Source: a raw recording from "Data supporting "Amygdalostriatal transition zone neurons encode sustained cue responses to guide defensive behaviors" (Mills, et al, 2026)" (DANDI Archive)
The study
The authors record neurons of the amygdalostriatal transition zone (ASt), between the amygdala and the tail of the striatum, in mice doing a Pavlovian task with a reward tone and a shock tone. They ask how these neurons represent threat and reward cues and how this relates to defensive behaviour.

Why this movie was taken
It is one recording of many, not chosen for its content: imaged trial 17 of 30 from trained, freely moving male Drd2-Cre mouse J907. A head-mounted one-photon Miniscope images Drd2-expressing ASt neurons with an unnamed calcium indicator (brighter when a neuron is active). Left: fluorescence, mostly out-of-focus glow. Right: local change from each pixel's baseline (30th percentile in this clip), smoothed over space and 3 frames, diffuse background subtracted; active cells are bright spots, and paired light and dark edges are residual motion. The clip runs 0 to 28.07 s, about 0.2 s per frame (3 raw frames averaged). The tone starts at 8.9 s (nominally 10 s); shock or reward delivery is not logged, and no reward-port entry was detected. Overhead tracking logs body speed near zero until about 14 s, highest at about 14 to 15.4 and 18.2 to 19.6 s. The movie is motion-corrected by the authors, cropped and enlarged; bleaching is uncorrected, scale unrecorded, orientation uncertain.

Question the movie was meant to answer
Does calcium activity in Drd2 neurons change around the shock-predicting tone, and if so, in which cells, when and for how long?

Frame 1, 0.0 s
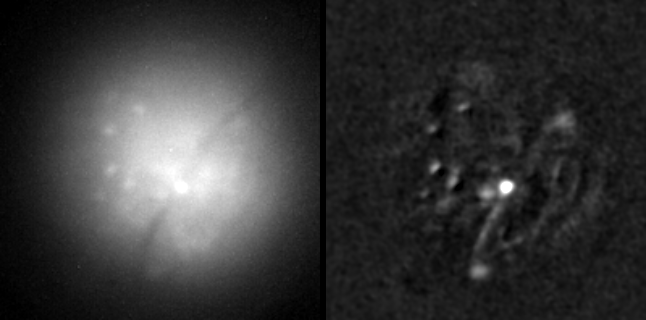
The amygdalostriatal transition zone lies where the amygdala meets the tail of the striatum, and the labelled cells here express Drd2. In the striatum, such cells are mostly GABAergic spiny projection neurons that stay hyperpolarised and quiet until convergent excitatory input drives them to fire; D2 receptors, coupled to Gi, lower their excitability when dopamine is present. ASt Drd2 neurons probably work similarly, receiving auditory and amygdala-related input that could carry a learned threat cue. Spiking opens voltage-gated calcium channels, so the indicator reports firing, but with a lag and a slow decay. The trial asks whether a shock-predicting tone, still 8.9 s away, recruits these cells, and which ones.

The population is sparsely active while the mouse is nearly still. One neuron near the centre of the field stands far above its own baseline, so it has probably just fired a burst unrelated to this tone, and a dimmer neighbour may be active too. The group of small spots to one side carries paired dark edges, so tissue shift can explain much of their signal. The streak leading away from the bright cell follows a dark, probable blood vessel in the raw fluorescence, so it is more likely vessel movement or changing blood absorption than a neurite.

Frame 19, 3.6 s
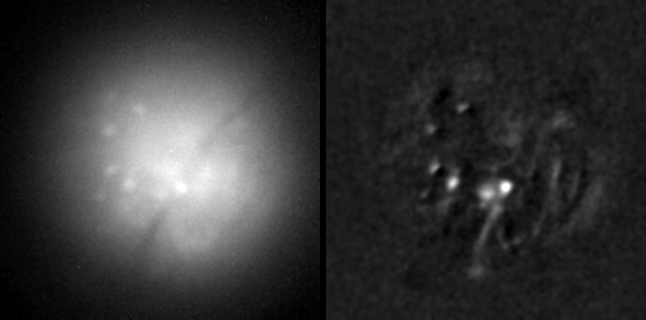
A second Drd2 neuron, in the group of small spots beside the central pair, fires spontaneously well before the tone. Its signal jumps between 0.6 and 1.2 s, then sinks gradually but is still raised at 3.6 s. A fast rise with a slow fall fits a short burst: calcium enters through voltage-gated channels within milliseconds, and the decline reflects calcium clearance and indicator unbinding, perhaps with some continued spiking. Tissue shift is a poor explanation, because nearby spots with dark edges barely change and this cell also brightens in the raw fluorescence.

The central neuron fades over the same seconds, consistent with decay from an earlier burst. Its dimmer, broader neighbour brightens modestly, so it is probably a separate, out-of-focus source becoming more active. The cells therefore follow different time courses while the mouse is nearly still, suggesting individual synaptic drive rather than a shared population event. This sparse, unsynchronised firing is the background any tone response must exceed.

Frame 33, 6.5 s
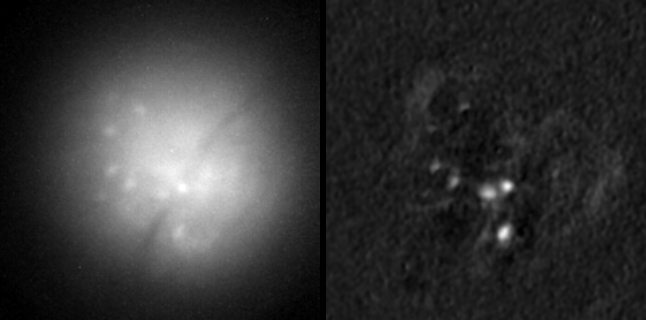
A third Drd2 neuron, beside the probable vessel and apart from the central pair, fires about 2.4 s before the tone. It is silent through 5.5 s, barely detectable at 6.1 s and bright by 6.5 s, in the raw fluorescence too. This abrupt rise in one compact spot, without a matching jump in its neighbours, fits a burst of spikes admitting calcium better than tissue shift. Its input is unseen, but probably converging excitation briefly lifted this cell out of its quiet state. The tone cannot be the trigger, though anticipation of a cue cannot be excluded.

The second neuron keeps sinking, while the central neuron declines slowly and its broader neighbour stays raised. Such a long central decline is slow for indicator decay alone, so my earlier single-burst reading is too simple: continued spiking, bleaching or tissue drift may contribute. The streak fades with the other motion edges while the central cells stay bright, strengthening the vessel interpretation.

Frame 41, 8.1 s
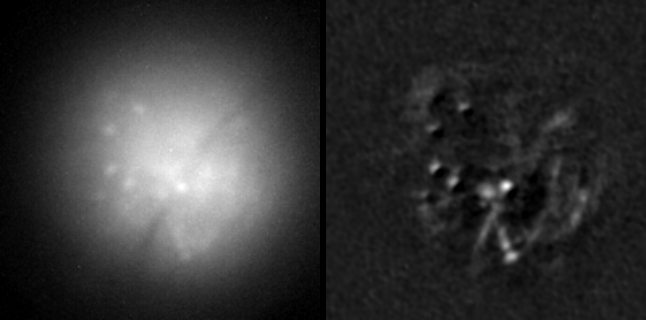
Before the tone, the signal I assigned to a third neuron travels instead of fading in place. Its peak spreads away from the central pair by 7.1 s, the starting point then dims, and a new bright spot lies farther along by 7.9 to 8.1 s. My reading of one burst in a fixed cell body is therefore too simple. A back-propagating spike would cross a dendrite in milliseconds, so this slow advance better fits neighbouring cells firing in turn, a calcium wave in a process, or fluorescent material moving beside the vessel. The frames cannot decide among these, but the rapid dimming, compared with the second neuron's slow decay, makes a moving source plausible.

A spot toward the far side of the field brightens around 7.3 to 7.5 s, possibly another active cell. By 8.1 s dark edges deepen beside many cells and vessel-like streaks strengthen, so tissue shift now contaminates the pre-tone baseline, while the central pair remains raised.

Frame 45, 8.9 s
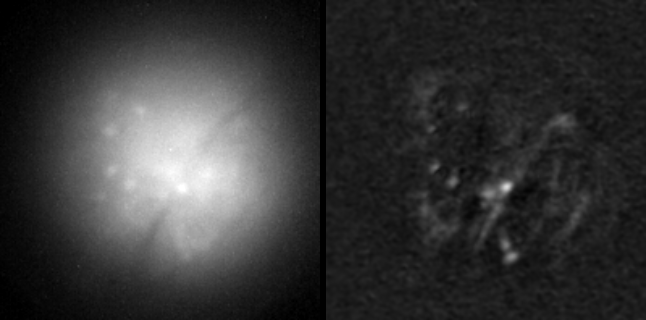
At tone onset, the Drd2 population shows no new burst, as expected: sound-driven input would need time to reach these cells, and the calcium signal lags their spikes. This is therefore the starting state, not evidence against a tone response.

Between 8.1 and 8.9 s the dark edges beside the small cells shrink and those cells dim together, most sharply after 8.5 s. Such a shared change fits tissue settling back better than many neurons falling silent at once. The central neuron stays bright, so it enters the tone already above baseline. The faint band lengthening beyond it toward another dark, probable vessel is more likely shifting vessel contrast than a process filling with calcium.

The source that had travelled now stops: its end spot and the shorter segment behind it hold position and fade gradually. This weakens my drifting-material explanation and favours fixed cells or processes clearing calcium, although some fading may come from the tissue settling.

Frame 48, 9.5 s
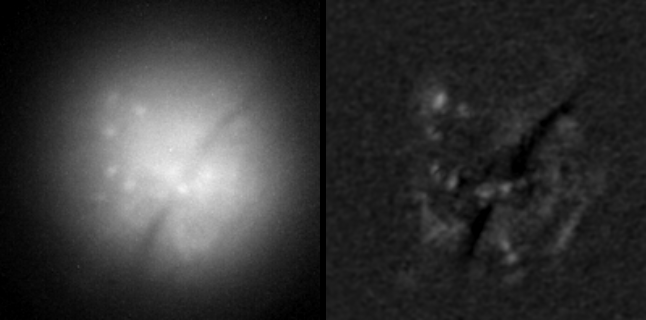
Within 0.6 s of tone onset, the probable blood vessel crossing the field starts to absorb more light. Both its segments darken from 9.3 s and strongly by 9.5 s, in the raw fluorescence too, where earlier there were bright streaks. This supports the vessel reading. More blood would absorb more light, but neurally driven dilation usually builds over about a second, so an abrupt pressure change or a focal shift as the mouse reacts is also possible. The small cells move by only a few percent of a cell width and keep their contrast, arguing against a large shift or general defocus.

The central neuron and its broad neighbour, which flank the vessel, fade together from about 9 s as the vessel darkens. The central neuron still stands out as a compact spot in the raw fluorescence, so shading probably takes much of its signal, but both cells had been active and a real fall in firing cannot be excluded.

One Drd2 neuron at the far edge of the small-cell group, faintly visible until now, brightens steadily from about 9.1 s. It is the first candidate tone response. Its neighbours do not brighten with it, so focus is a weak explanation, but a single trial leaves its link to the tone uncertain.

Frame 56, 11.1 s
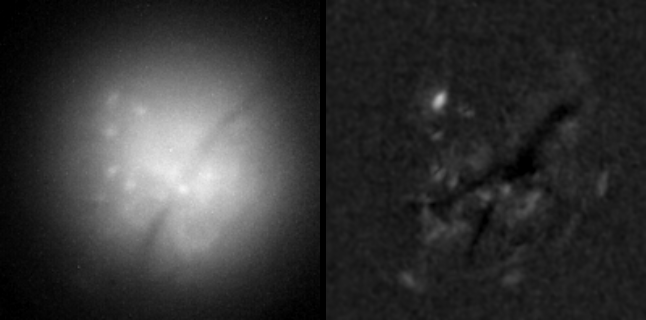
The candidate tone-responsive Drd2 neuron, at the far edge of the small-cell group, keeps brightening until about 10.1 s and then holds a bright plateau to 11.1 s. The other small cells keep their raw contrast to within about 5%, so neither tissue shift nor a general change of focus explains this well. The travelling source before the tone lost half its signal in about a second at each point, so this indicator can fall that fast, and a plateau of a second therefore suggests repeated spiking that keeps calcium entry matched to clearance, probably under continuing excitatory drive.

The vessel absorbs most around 10.1 to 10.3 s, when a thinner branch toward the small cells also darkens, then it recovers. The lower segment clears fastest while the thin branch persists. The main band deepens by about a third without measurably widening, so higher blood content is possible but visible dilation is not shown, and a focal shift at the vessel's own depth remains possible. The central neuron fades further and partly returns as the vessel clears, supporting some shading; its old broad neighbour stays dim.

A new diffuse source emerges from about 10.5 s on the opposite side of the central neuron from that neighbour. Broad spots at the margins also strengthen, the far lower one having started to rise around tone onset. These may be deeper cells joining more slowly.

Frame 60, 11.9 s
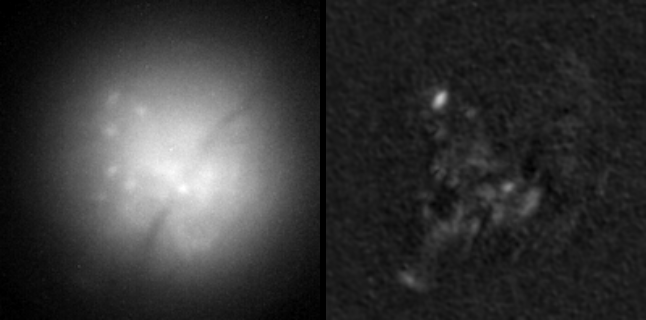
The candidate tone-responsive Drd2 neuron stays active while the vessel disturbance ends, which strengthens the case for real firing. Its signal holds its plateau to 11.9 s, 3 s after tone onset, as the vessel's dark band fades steadily and is mostly gone. A focal shift that lifted this cell should have reversed with the vessel. Sustained spiking under continued excitatory drive therefore looks likely, because brief events elsewhere in this field decayed within one to a few seconds; one trial cannot tie it to the tone.

The central neuron regains some signal as the vessel clears, again fitting lifted shading, but it stays below its pre-tone level. Its old broad neighbour, toward the small cells, hardly recovers, so activity there has probably fallen. The source brightening now is a different one: an elongated, broad glow on the other side of the central neuron, absent before the tone. It gains steadily as the vessel clears, and probably reports out-of-focus activity of another cell or process.

Two of the broad marginal spots fade as the vessel recovers, so they are weak candidates for deeper cells joining late. The third, at the far lower margin, keeps strengthening and remains a possible active cell. The response, if real, is still sparse.

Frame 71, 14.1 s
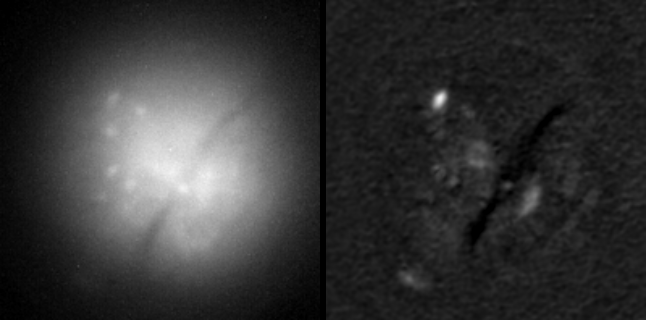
The mouse is about to move, and the probable vessel again absorbs more light: its upper end and lower segment begin darkening by 13.7 s, and the whole length is dark by 14.1 s. Body speed is logged as rising from about 14 s, so arousal or muscle tensing before movement may be raising blood volume or shifting focus. The central neuron dims as this happens, repeating its earlier loss beside a dark vessel and again favouring shading over silencing.

The candidate tone-responsive neuron does more than hold: its signal climbs by about a fifth between 12 and 13.5 s, before the vessel darkens and while the mouse is still. A focal jump tied to the vessel does not explain that, so spiking has probably increased or calcium accumulated. Its drive is unknown.

The new elongated source beside the central neuron ramps up to about 13.3 s, well before the vessel darkens, then slips back a little. This slow rise, reached more than four seconds after tone onset, looks like real out-of-focus activity rather than lifted shading, and makes it a second, slower candidate for activity during the tone. Another diffuse patch, between the small cells and vessel, becomes clearer gradually and could be late activity or altered background.

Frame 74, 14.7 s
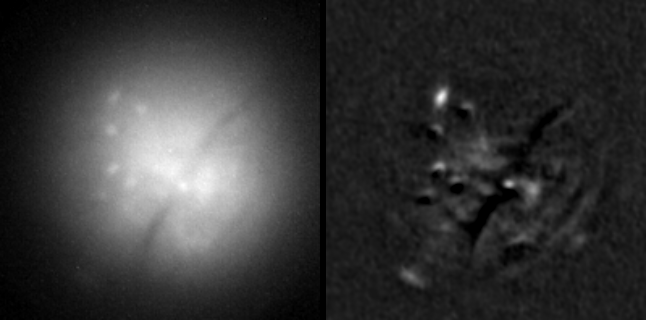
The mouse has started to move, and the brain now shifts under the lens, so the apparent changes in many Drd2 neurons are mostly mechanical. From 14.3 s, and strongly by 14.5 s, nearly every small cell gains a light edge on the side toward the candidate neuron's end of the group and a dark edge opposite. Independent firing would not give so many cells the same polarity. Some dark edges outweigh their light partners, and one small cell dims in the raw fluorescence, so slight defocus probably adds to the shift.

The central neuron's return carries the same paired edges and is not evidence of a new burst. The broad source beside it is distorted too, so its change cannot be read as activity. The vessel was already dark before this shift, so sideways movement did not start its darkening, though it now reshapes it.

The candidate tone-responsive neuron moves with the tissue but stays bright as a whole, consistent with sustained activity that began well before movement.

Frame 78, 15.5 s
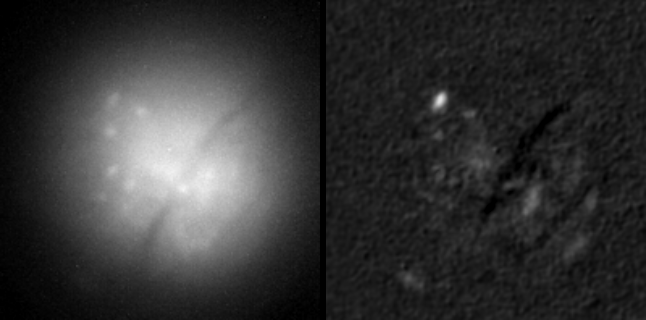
The tissue settles back under the lens as the first movement bout ends (logged speed is highest until about 15.4 s), and most of the apparent activity disappears with it. The paired edges on the small Drd2 cells hold through 14.9 s, weaken together from 15.1 s and are nearly gone by 15.5 s, confirming that they were mechanical rather than a movement-related burst.

The candidate tone-responsive neuron keeps its signal as these edges vanish, 6.6 s after tone onset, so its activity outlasts the displacement and probably reflects continued spiking. The broad source beside the central neuron also persists, supporting real out-of-focus activity.

The central neuron falls almost to its baseline. The vessel's lower segment clears, but a dark band still crosses beside this cell, so shading and a true drop in firing cannot be separated. Diffuse patches toward the far margin strengthen alongside another dark band, so vessel contrast may explain them better than newly recruited cells.

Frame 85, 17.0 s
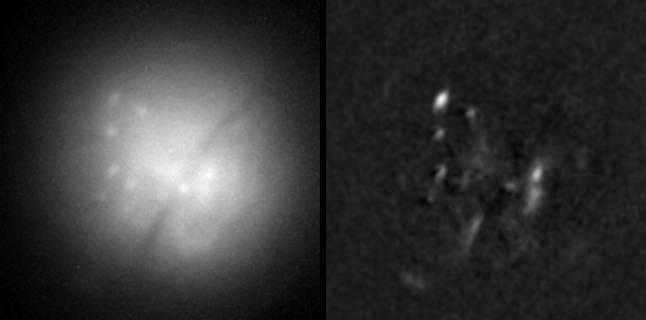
A further Drd2 neuron starts to fire between the logged fast-movement bouts. It lies beyond the vessel and the central neuron, at the upper end of the elongated broad source. It is silent through 15.8 s, emerges at 16.1 to 16.3 s and keeps rising to 17.0 s as a compact spot, in the raw fluorescence too. No dark band had been covering it, and small cells elsewhere keep their contrast, so neither lifted shading nor sharper focus explains its rise; calcium entering with a run of spikes does. The elongated source had been bright for more than four seconds while this cell stayed flat, so it is probably a separate cell or process rather than this neuron's own glow.

The central neuron returns only as a weak spot at 16.6 to 17.0 s while the dark band beside it fades. The vessel's absorption eases only modestly in the raw fluorescence. A light streak appears on one flank of the lower segment as the tissue shifts sideways and the small cells regain faint dark edges, so that streak is displacement rather than a fall in blood volume below rest.

The candidate tone-responsive neuron remains bright 8.1 s after tone onset. The diffuse patches toward the far margin fade with their adjacent dark band, which favours vessel contrast as their source.

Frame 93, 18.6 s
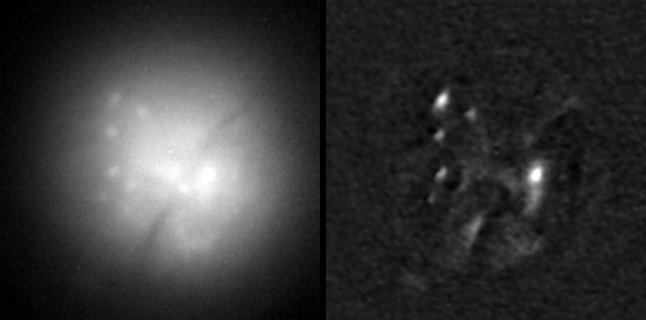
The late Drd2 neuron, beyond the vessel from the small cells, is now probably firing repeatedly. Its compact signal climbs steadily from 17.0 s, is strong by 17.8 s and reaches a high level by 18.1 to 18.6 s, in the raw fluorescence too. The vessel's upper segment darkens again along a thin line around 17.6 s while the cell keeps brightening, and the small cells keep their contrast, so neither shading nor focus explains this rise. A climb over two seconds suggests calcium accumulating across many spikes. It begins about two seconds before the fast movement logged from 18.2 s, although the mouse was already moving at lower speed, so it could relate to movement, the late tone or an unlogged outcome. In a nearby tail region that may include the ASt, some indirect-pathway neurons become active when mice start moving again (PMC9897731), which makes a movement link plausible but not shown here.

The candidate tone-responsive neuron remains bright 9.7 s after tone onset, and the elongated source persists. The early central neuron stays near its baseline. The small cell that fired at about 1 s shows a dark flank from about 17.3 s, but its contrast barely changes once the tissue shift is allowed for, so displacement explains the dip better than reduced firing. The far lower marginal spot fades by 18.6 s.

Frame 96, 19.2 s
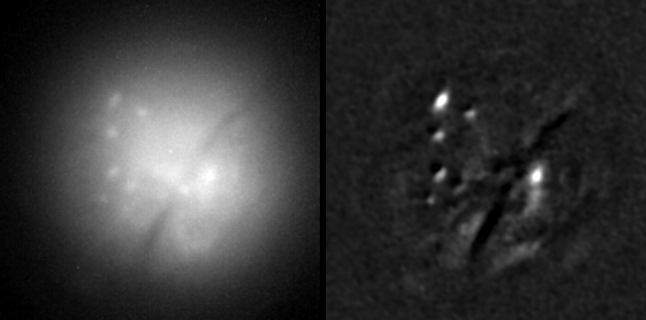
The probable vessel absorbs more light for a third time, as the tone reaches its nominal end at 18.9 s. Its lower segment darkens from 18.8 s and strongly by 19.0 s, followed by the upper segment, until most of its length is dark at 19.2 s. This time the lower segment darkens after fast movement began (18.2 s), so blood volume may be rising with exertion or arousal; a shock at tone end is also possible but not logged. A light flank persists along the lower segment, however, so displacement or defocus may contribute.

The late neuron stays bright beside the vessel, near the top of its rise. The early central neuron, which lies against the vessel, instead disappears into the spreading dark band, so shading depends on a cell's position and does not touch the late cell's core.

The small cells gain matching dark edges on the same side because the tissue has shifted to its farthest point in the clip, about a tenth of a cell width. The candidate tone-responsive neuron brightens again between 18.6 and 19.2 s, 10.3 s after tone onset. Two neighbours sharpen slightly with the shift, but by much less, so part of this gain is probably added spiking around the tone's end. The elongated source persists.

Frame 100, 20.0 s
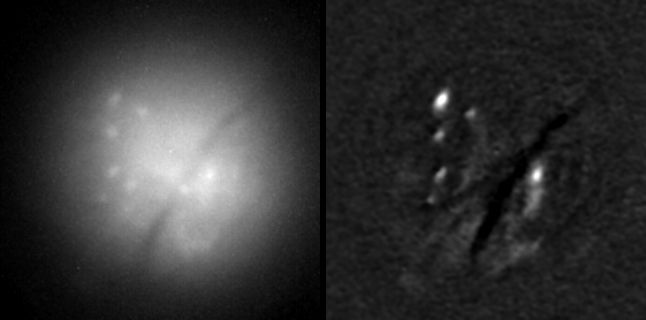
The probable vessel now absorbs more light along its whole visible length, and it stays dark while the tissue partly settles. The dark stretch over the early central neuron fills in from 19.4 s and joins both segments by 19.6 s. The small cells' dark edges shrink mainly after 19.6 s, when the logged fast movement ends, and are faint by 20.0 s, as is the light flank beside the lower segment. Sideways displacement therefore explains little of the remaining darkening. A larger blood volume after exertion or arousal fits better, although a focal shift remains possible.

The late neuron stays bright on the vessel's far flank but weakens slightly after about 19.6 s. The edge of the dark band could trim it, as could slower spiking that lets calcium clear, but it has not fallen silent. The early central neuron lies under the band, so its activity cannot be read here. The elongated source persists. The candidate tone-responsive neuron keeps its high signal 11.1 s after tone onset and just over a second after the nominal tone end, as the edges fade, so its activity again outlasts the movement. No new cell clearly joins.

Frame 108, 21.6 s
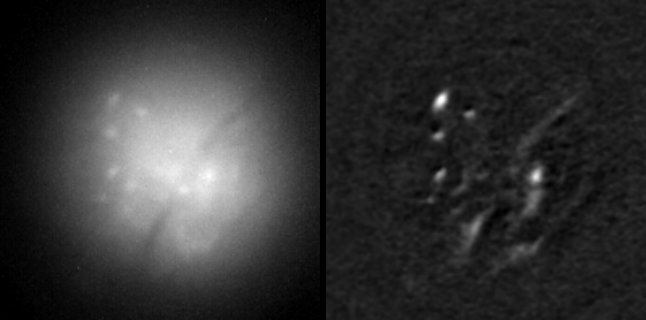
The probable vessel releases its extra absorption again after the fast movement, fitting blood volume falling as the mouse calms. Its upper segment clears first, mostly by 20.6 s, and the lower segment follows by 21.4 s, when both become light streaks. In the raw fluorescence the lower segment is still slightly darker than before the tone, and the tissue remains displaced, so these streaks need not mean that the vessel has emptied below its resting level.

The late Drd2 neuron does not brighten as the vessel clears; it loses about a fifth of its signal between 20.0 and 21.6 s. Shading therefore cannot explain this fade, and slowing spiking with calcium clearance becomes likelier. The early central neuron reappears as a compact spot in the raw fluorescence but stays well below its pre-tone level. Faint dark edges returning on small cells at 21.6 s leave a small contribution from shift possible.

The candidate tone-responsive neuron stays bright 12.7 s after tone onset, but it has passed its peak and begins to decline after about 21 s, roughly two seconds after the nominal tone end. It is probably still spiking, though less than before. The elongated source persists.

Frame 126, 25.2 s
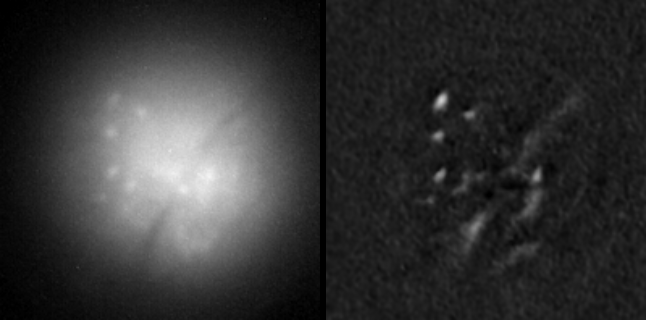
The late Drd2 neuron is winding down, probably because its excitatory drive has weakened and calcium is being cleared faster than spikes replace it. Its signal falls gradually across the whole interval, dimming in the raw fluorescence too, and leaves a narrow remnant at 25.2 s, less than half of its peak. Much of this loss precedes the dark patch seen beside it from 24.0 s, and the neighbouring vessel segments stay lighter than baseline, so shading can have trimmed its flank but does not explain the decline. It takes about three seconds to lose half its peak signal, whereas the travelling source before the tone took about one, so tapering spikes fit better than an abrupt stop.

The candidate tone-responsive neuron remains the brightest cell 16.3 s after tone onset but has lost about a third of its gain since 21.6 s. Neighbouring small cells hold their contrast, so bleaching is a poor explanation and reduced spiking a better one. The elongated source also weakens slowly. Its separateness from the late neuron rests on its earlier onset, not on this shared decline.

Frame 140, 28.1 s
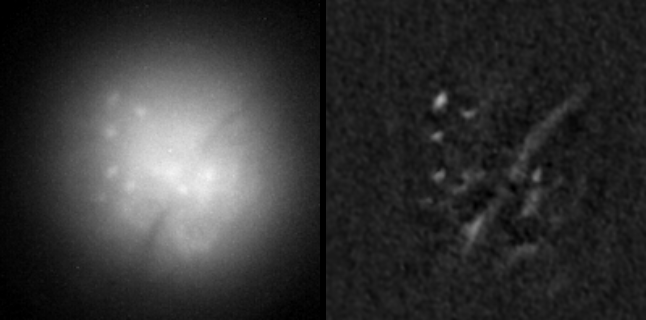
The probable vessel relaxes to its lowest absorption since the fast movement, returning to about its pre-tone level and fitting blood volume falling further. Its upper segment lightens from 26.3 s into a continuous streak, and the lower segment extends toward it by 27.1 to 27.7 s, though a dark patch persists between the early central neuron and the late one. Dark edges flare on several small cells at 27.7 s and partly relax by 28.1 s, so tissue shift adds to the final pattern.

The late neuron keeps only a weak, steady remnant, with no new burst. The early central neuron stays near its baseline. The elongated source is weaker than at the tone's end but holds steady over these last seconds.

The candidate tone-responsive neuron remains brightest 19.2 s after tone onset, at about half of the gain it had near the tone's end. The decline is gradual and neighbouring cells keep their raw contrast, so falling activity fits better than bleaching. A signal this prolonged would need sustained drive or very slow calcium clearance. This trial therefore suggests one early, persistent cell, a slower diffuse source beside the vessel and one late transient cell, not a population-wide response; linking any of them to the tone requires repeated trials.

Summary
ASt Drd2 neurons, if they resemble striatal spiny neurons, stay quiet until convergent excitation drives spikes; calcium entry then brightens the indicator. Before the tone, individual cells were active at different times: a central neuron and its broad neighbour, a small cell at about 1 s, and a source near the vessel at 6.5 s whose signal travelled until about 8 s. From about 9 s, just after the tone (8.9 s), one cell at the far edge of the small-cell group rose, was bright by 10.1 s, climbed further to a peak near 19.3 s, just after the nominal tone end (18.9 s), and had lost half of its gain by 28.1 s. A new elongated, broad source beside the vessel ramped up from about 10.5 to 13.3 s. A late neuron at its upper end fired from about 16.2 s, was near its peak from 18 to 20 s and then faded gradually. The central neuron and its broad neighbour dimmed as the vessel darkened at tone onset and never regained their initial brightness, so shading alone probably does not explain their decline. The probable vessel darkened around 9.5, 14 and 19 s.

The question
Partly. One Drd2 neuron, faint before the tone, starts to brighten within about 0.4 s of it and stays raised for at least 19 s. Its neighbours keep their raw contrast to within about 10%, so movement, focus and bleaching explain it poorly. The elongated source, and a diffuse spot at the lower margin, are slower and weaker candidates. The late neuron is active from about 16 s, around movement and the tone's end, and cannot be assigned to the tone. Most small cells show mainly motion edges, so I see no population-wide response. One trial cannot show that the change was caused by the tone or by learning. In one trial from an unpaired control mouse, several cells also brightened within about 0.5 to 2.5 s of the tone, and one stayed raised for about ten seconds; that mouse also had comparable events before its tone. Shock delivery is unknown.

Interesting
1. The vessel's absorption rises just after tone onset and around both fast-movement bouts. Its dark band deepens by about a third without measurably widening, while small cells keep their contrast. Blood absorbs light, and changes in its volume or oxygenation can mimic fluorescence signals (PMC12119086). I am confident that it recurs, less sure of the cause. In a no-tone recording of the same mouse the vessel's contrast also fluctuated, over a narrower range. Recording a calcium-independent fluorophore or isosbestic signal with pupil size and heart rate would test it.

2. One neuron stays bright for 19 s, strengthening through the tone and declining after its nominal end. In the tail of the striatum, indirect-pathway neurons showed persistent activity while mice withheld action to a sound (PMC13426436). Here the cell stays bright through running, and the mouse was equally still before the tone, so immobility alone does not explain it; holding a threat state is a guess. The late neuron could relate to movement, as reported for some indirect-pathway neurons of the ventral tail striatum (PMC9897731), or to an outcome. Confidence is low. Aligning many trials to tone, movement and logged outcome, with electrophysiology to measure spiking, would separate these.

3. Signal travels beside the vessel from 6.5 to 8.1 s, then stops and fades. It lights discrete positions in turn, which favours neighbouring cells or parts of a process over drifting material. I am confident that the signal's position changes, not of its source. Two-photon imaging with a structural marker would identify it.

